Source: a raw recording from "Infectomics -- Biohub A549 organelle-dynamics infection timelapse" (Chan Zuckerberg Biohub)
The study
Live A549 human lung adenocarcinoma cells carrying fluorescent reporters were imaged in 3D over time on Mantis, a combined label-free and light-sheet microscope. Three conditions were filmed with this marker, 81 fields each: uninfected (B2), dengue virus at MOI 5 (B3) and Zika virus at MOI 5 (B4).

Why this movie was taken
It is one of many fields collected to record organelle and cell dynamics during infection; it was not chosen for what it shows and may be uneventful. This is a dengue field. Left: fluorescence, green = CAAX-mScarlet (plasma membrane), magenta = H2B-IFP (nucleus). Right: label-free phase of the same field, one plane. 0.260 µm per pixel; 11 frames, 120 min apart, 5 h to 25 h after infection (taking the archive's 'hours post perturbation' as the first frame). Virus was added before filming began. No channel reports which cells are infected. The fluorescence is a projection that may not span the cells' whole depth, shown with gamma 0.7 and fixed contrast; the brightest parts can saturate. Bleaching, drift and focus were not corrected. Fields of one well can overlap, so they are not independent replicates.

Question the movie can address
Do the shape, membrane, nuclei, number or phase appearance of the cells change over these hours of dengue exposure, and does any change differ from uninfected fields?

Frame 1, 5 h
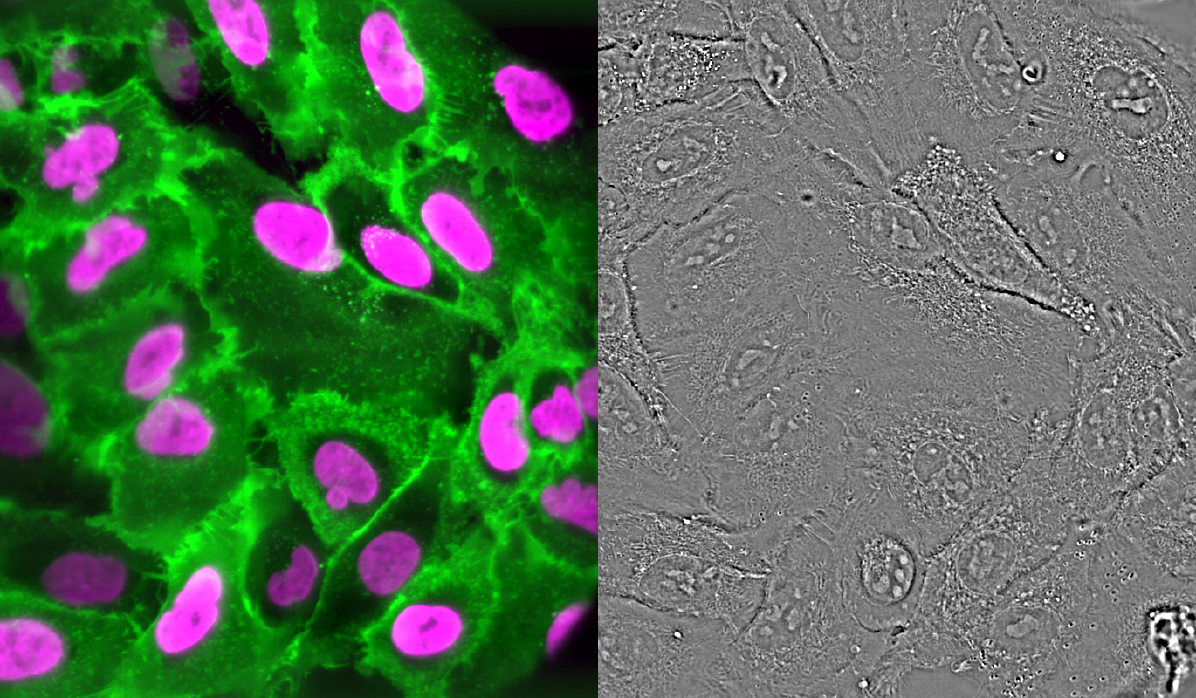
These are A549 lung carcinoma cells, an epithelial line that spreads flat and keeps crawling and dividing even when crowded. CAAX-mScarlet is lipid-anchored to the inner face of the plasma membrane, so it reports edges, folds and some internalised membrane; H2B-IFP sits in chromatin and reports nuclear shape and division. Dengue virus enters by endocytosis and, in other work, translates and copies its RNA on remodelled ER, with progeny usually released from roughly 12 to 24 h. The experiment asks whether that burden, or the cell's antiviral response, eventually alters shape, survival or division.

At 5 h the cells form a nearly continuous, healthy-looking sheet. Membrane is concentrated where ruffled, fringed margins meet or overlap, with fine protrusions reaching across neighbours. One narrow strip is almost free of CAAX; it ends at a cell with a dim nucleus and weak CAAX, so it may be a real gap or partly that cell's poorly labelled body. Small CAAX puncta on the broad central cell are probably endocytic vesicles or short surface protrusions. Every clear nucleus is in interphase, with nucleoli visible in phase and no condensed mitotic chromosomes. Several nuclei are notched or budded, but this aneuploid line often shows that without infection. One narrow, thicker, granule-rich cell is wedged between flatter neighbours; it may be contracted or simply squeezed. A phase-dense clump at the field's lower edge is probably an earlier dead cell. Nothing here identifies an infected cell, so this serves as the early baseline.

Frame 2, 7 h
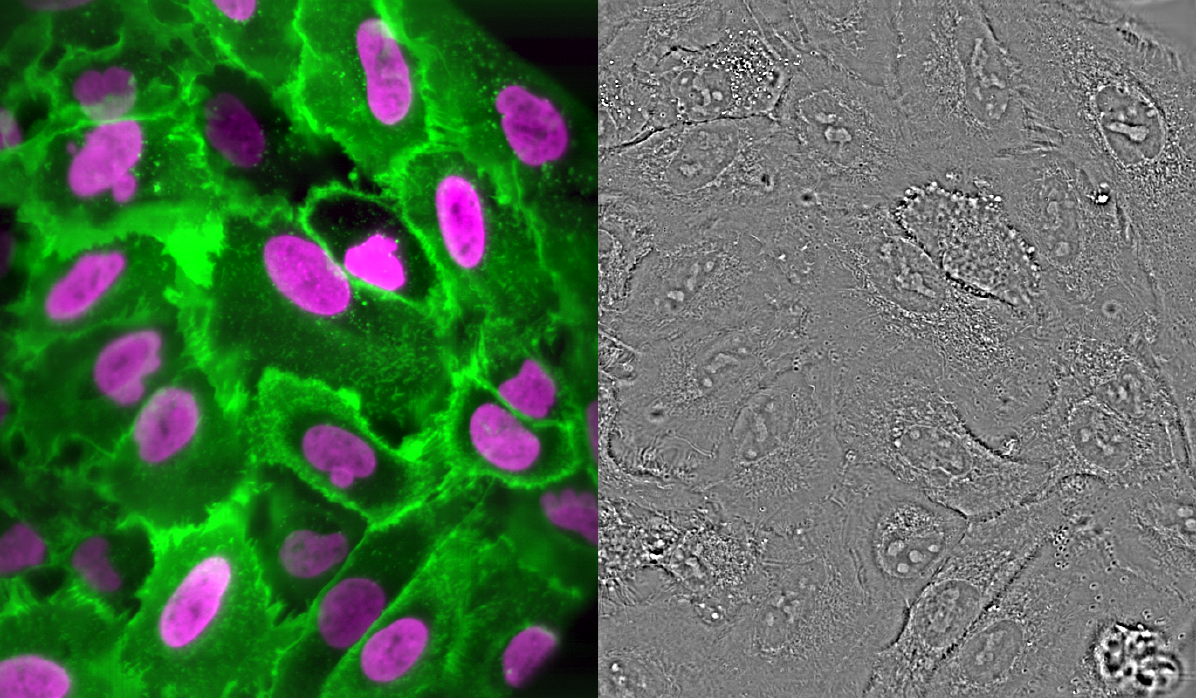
The granule-rich cell wedged between flatter neighbours has changed most: it has shortened from a spindle into a broad, thick oval, and its smooth interphase nucleus has become a smaller, intensely H2B-bright mass with a jagged edge. Phase no longer shows a clear nuclear outline or nucleoli there. Simple squeezing, offered at 5 h, now looks insufficient. The cell may be entering mitosis, with condensing chromosomes and retracting adhesions, or beginning to die, with chromatin collapsing under a still-continuous CAAX boundary. Saturation hides whether individual chromosomes are present, so two daughter nuclei or fragmentation later would decide it. Neither outcome would by itself implicate dengue.

The other cells keep crawling: their nuclei shift and ruffled margins redistribute. The dim-nucleus cell, partly hidden under neighbours' membrane at 5 h, has moved into the CAAX-dark strip beside it; its nucleus and scattered puncta now lie within the dark area, so much of that area is a weakly labelled cell, not bare substrate. Nuclei remain largely interphase, with nucleoli, and the sheet stays spread, so there is no field-wide injury at 7 h.

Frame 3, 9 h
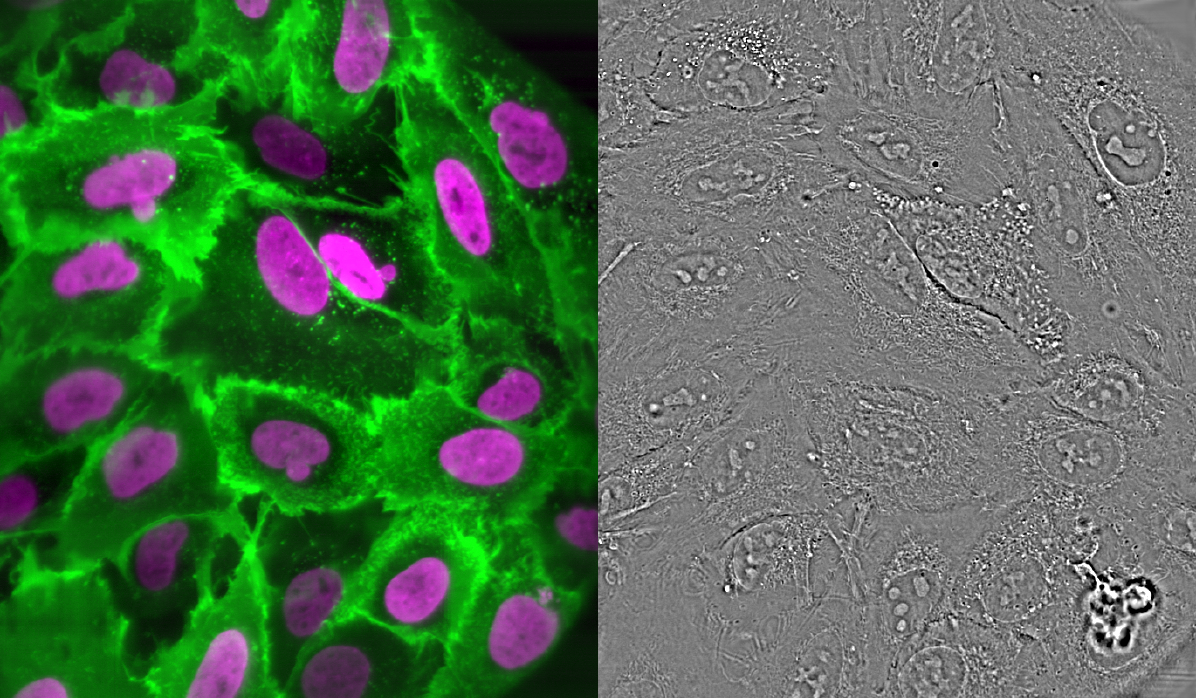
The granule-rich cell has apparently recovered from its contraction: it has spread again, and its compact nucleus is once more a smooth oval, with nucleoli visible in phase and dark, H2B-poor spaces in the chromatin. That weakens the 7 h suggestion of early death, and with no second daughter nucleus visible, division is not supported either. Temporary contraction that stacked chromatin into a thicker nucleus is the simplest reading, although an aborted mitosis between frames is possible. A small bud now projects from this nucleus, and its cytoplasm remains granular, so some stress may persist.

Around it, the sheet keeps rearranging. The broad central cell carries more bright CAAX puncta beside the shared border, probably endosomes accumulating near its nucleus. Below it, two cells have spread into broader contact, while lower neighbours have pulled apart, leaving thin membrane tethers. The budded nucleus in one of the spreading cells keeps its lobe, suggesting a stable irregularity rather than fragmentation. Nothing yet separates dengue effects from ordinary A549 motility.

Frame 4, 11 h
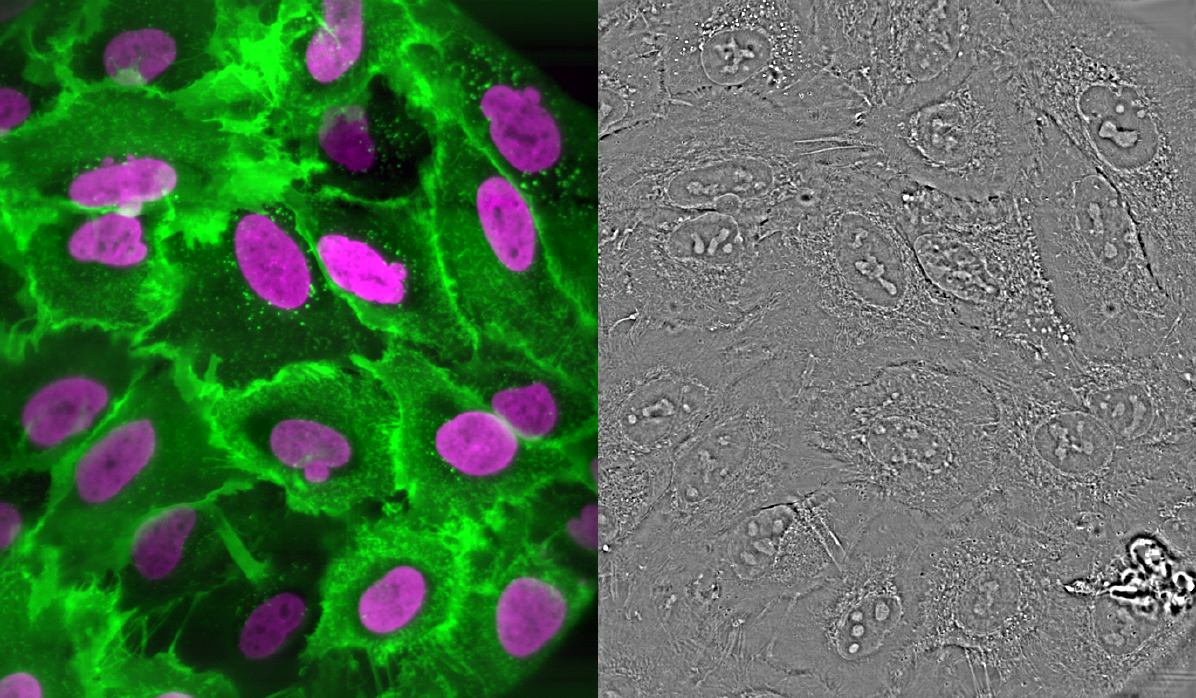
The formerly contracted, granule-rich cell keeps recovering. Its nucleus has lengthened and broadened, nucleoli and a clear outline are easy to see in phase, and the coarse granules have thinned, remaining mainly along one margin. This fits renewed spreading that flattens the nucleus, and further weakens the early-death reading. Its small H2B bud persists without the nucleus breaking up; a nuclear bleb or attached micronucleus is possible.

Neighbours are crawling over and under one another. The ruffled cell has pushed its lamella toward the dim-nucleus cell, whose nucleus has moved away and is now partly crossed by CAAX-rich membrane. Elsewhere, two pairs of nuclei have come close together, one apparently overlapping, without signs of division or fusion. In the broad central cell, puncta now surround more of the nucleus and look larger, consistent with endosomes gathering there, although its nucleus stays smooth. Dengue replication could be under way, but no shared injury appears, and endosome clustering alone is not specific to infection.

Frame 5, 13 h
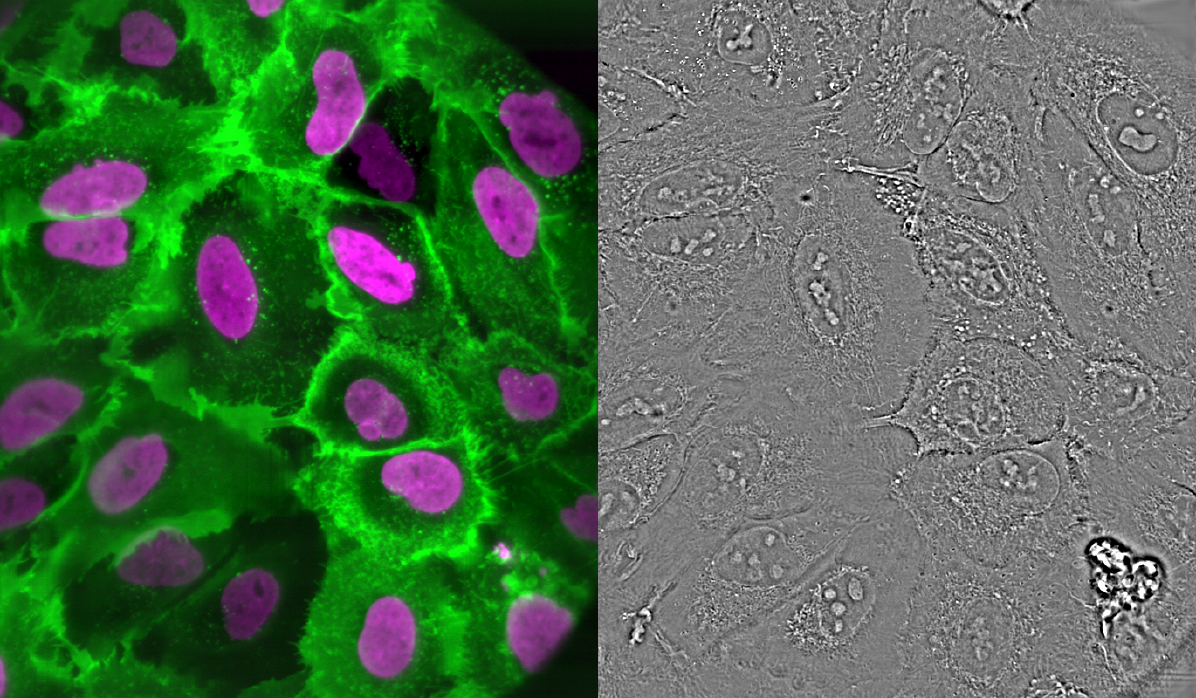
The sheet is still remodelling by crawling, now with one clear contraction. The cell with the budded nucleus has withdrawn its margin on the side facing the broad central cell, gaining a sharp phase edge and a pointed, probably still-anchored corner. Its nucleus has rounded and folded into lobes around the persisting bud, likely because reduced spreading relaxes the flattening force on it. The central cell has shifted the other way and occupies a wide area. CAAX puncta still lie around its nucleus in about the same number as at 11 h, so the endosome gathering has stopped growing.

The close nuclear pair beside the budded cell has separated, supporting overlap rather than fusion. The dim nucleus has elongated and become scalloped where a neighbour presses close. The formerly contracted cell remains spread, its bud retained.

The phase-dense clump present at the field's edge since 5 h carries CAAX and H2B fragments, brighter than the few seen beside it at 9 h, so it is probably dead-cell remains; no resident cell was seen dying. Nothing specifically implicates dengue.

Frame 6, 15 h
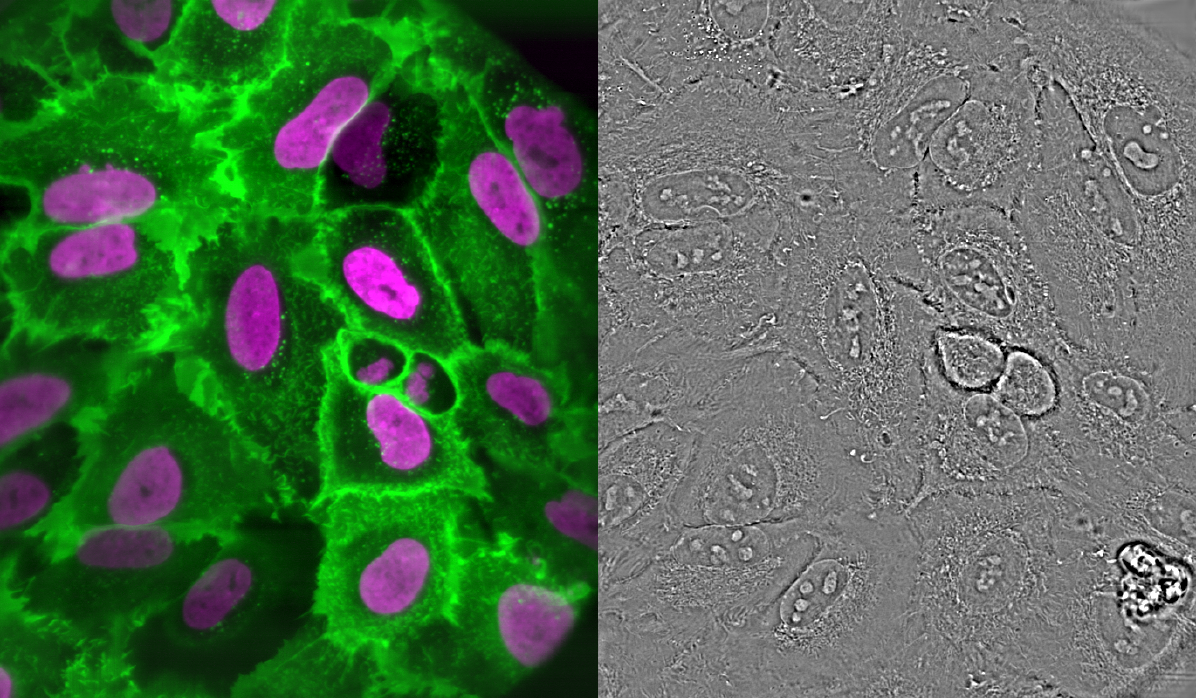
The cell with the budded nucleus has almost certainly divided. In its place sit two rounded, similar-sized cells pressed together, each enclosed by continuous CAAX membrane and holding a small, lumpy H2B mass. This fits telophase or very early G1, after cytokinesis has largely partitioned the cytoplasm but before nuclei re-expand and daughters respread. Apoptotic fragmentation is less likely given the matched pair and intact boundaries. The 13 h withdrawal and nuclear rounding, which I put down to reduced spreading, now look more like preparation for mitosis. The lobed chromatin may be incomplete nuclear reassembly or missegregation; smooth, growing nuclei would favour the former.

The neighbour below has crawled up against the daughters. The formerly contracted cell's nuclear bud now reads as a broad bulge at the same end of the nucleus; whether it is a bleb or an overlapping micronucleus cannot be told from this view. The dim nucleus is now indented and pressed against its neighbour, with more CAAX puncta around it.

At least this cell can still divide at 15 h, though whether it is infected is unknown.

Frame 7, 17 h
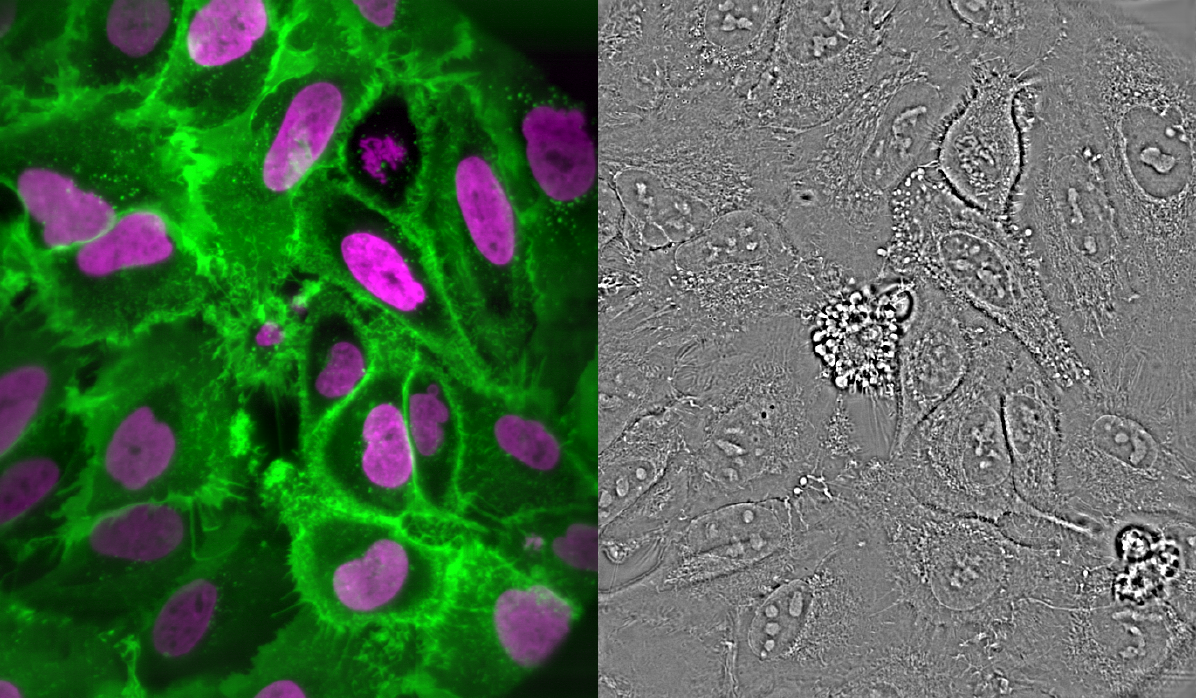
The broad central cell has apparently died, the first resident-cell death seen here. Where its smooth interphase nucleus lay at 15 h, phase now shows a compact cluster of blebs with small, separate H2B masses, fitting apoptosis: caspase-driven contraction, blebbing and nuclear breakdown within two hours. Thin CAAX fibres cross the gap beside it, and neighbours' fringed margins are moving onto the vacated area. The timing suits dengue-induced death, but one death could equally be sporadic.

The dim-nucleus cell has meanwhile entered mitosis. Its chromatin has condensed into a ragged array resembling prometaphase, while the cell has drawn in and thickened, leaving fringed margins. The two daughters have respread with larger interphase nuclei, confirming division. One nucleus is smooth and indented, favouring normal reassembly; the other stays lobed with a small bud, so missegregation remains possible.

The formerly contracted cell has elongated and regained beaded phase granules at its ends; its nuclear bud persists.

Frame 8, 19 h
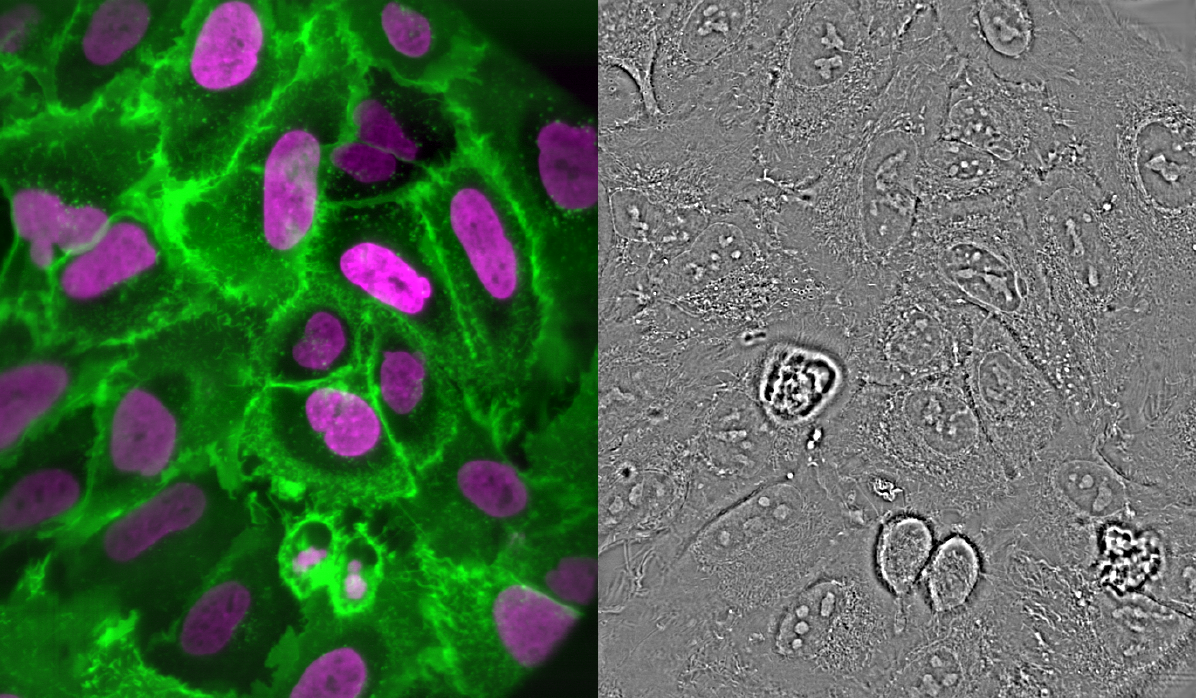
Two cells have completed chromosome separation within this interval, so proliferation continues at 19 h. The dim-nucleus cell, in prometaphase at 17 h, now forms two daughters, their similarly dim interphase nuclei separated by a CAAX border and already showing nucleoli. Below the earlier daughters, the cell with the indented nucleus has become two matched, rounded cells with compact H2B masses, fitting telophase or very early G1; their paired, intact boundaries argue against apoptosis.

The earlier daughter with the lobed nucleus has become smoother and lost its obvious bud, favouring delayed nuclear reassembly over missegregation. The formerly contracted cell keeps its bud, but its beaded granules have largely cleared, so that stress or retraction was again temporary.

The apoptotic remains have compacted into a rounded clump without clear H2B fragments, perhaps because the chromatin has degraded or lies outside the projected depth. Neighbours have spread across the gap. Dengue exposure has not broadly blocked division here, but these cells' infection status remains unknown.

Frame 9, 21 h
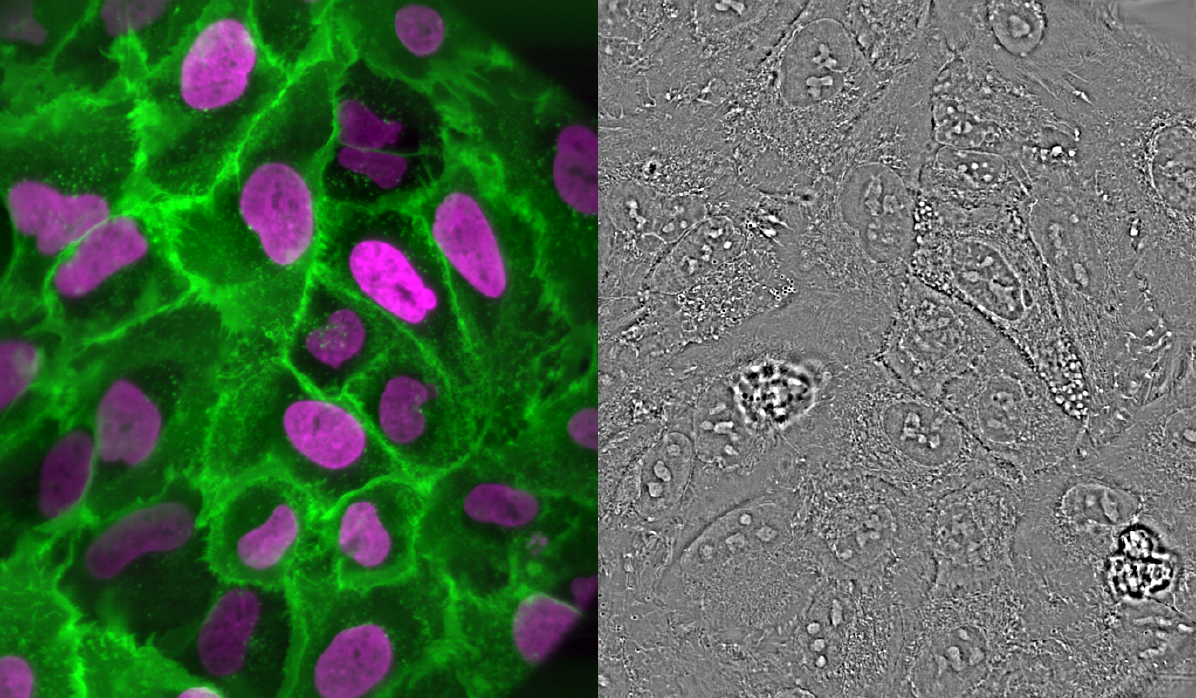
The late-dividing pair has completed its return to interphase: the two rounded cells of 19 h have flattened into separate daughters, each rebuilding adhesions within a ruffled CAAX border. Their compact chromatin has expanded into larger, indented nuclei with nucleoli, confirming division and ruling out apoptosis. The cell just above has a smoother, oval nucleus, its earlier notch gone.

One of the earlier daughters now has a deep nuclear notch beside a small, dim H2B bud, so the smoothing reported at 19 h did not settle the question: a bleb or micronucleus from missegregation is again possible. Its sister carries CAAX puncta over its nucleus, probably endosomes.

The formerly contracted cell has narrowed into a spindle, and coarse, phase-bright granules have returned at both ends, more prominently than before. These may be lipid droplets or vacuoles crowded by retraction; infection could contribute, but their earlier disappearance argues against steady decline. Its bud persists. No new death is evident, and the apoptotic remains have flattened and become less sharply bounded.

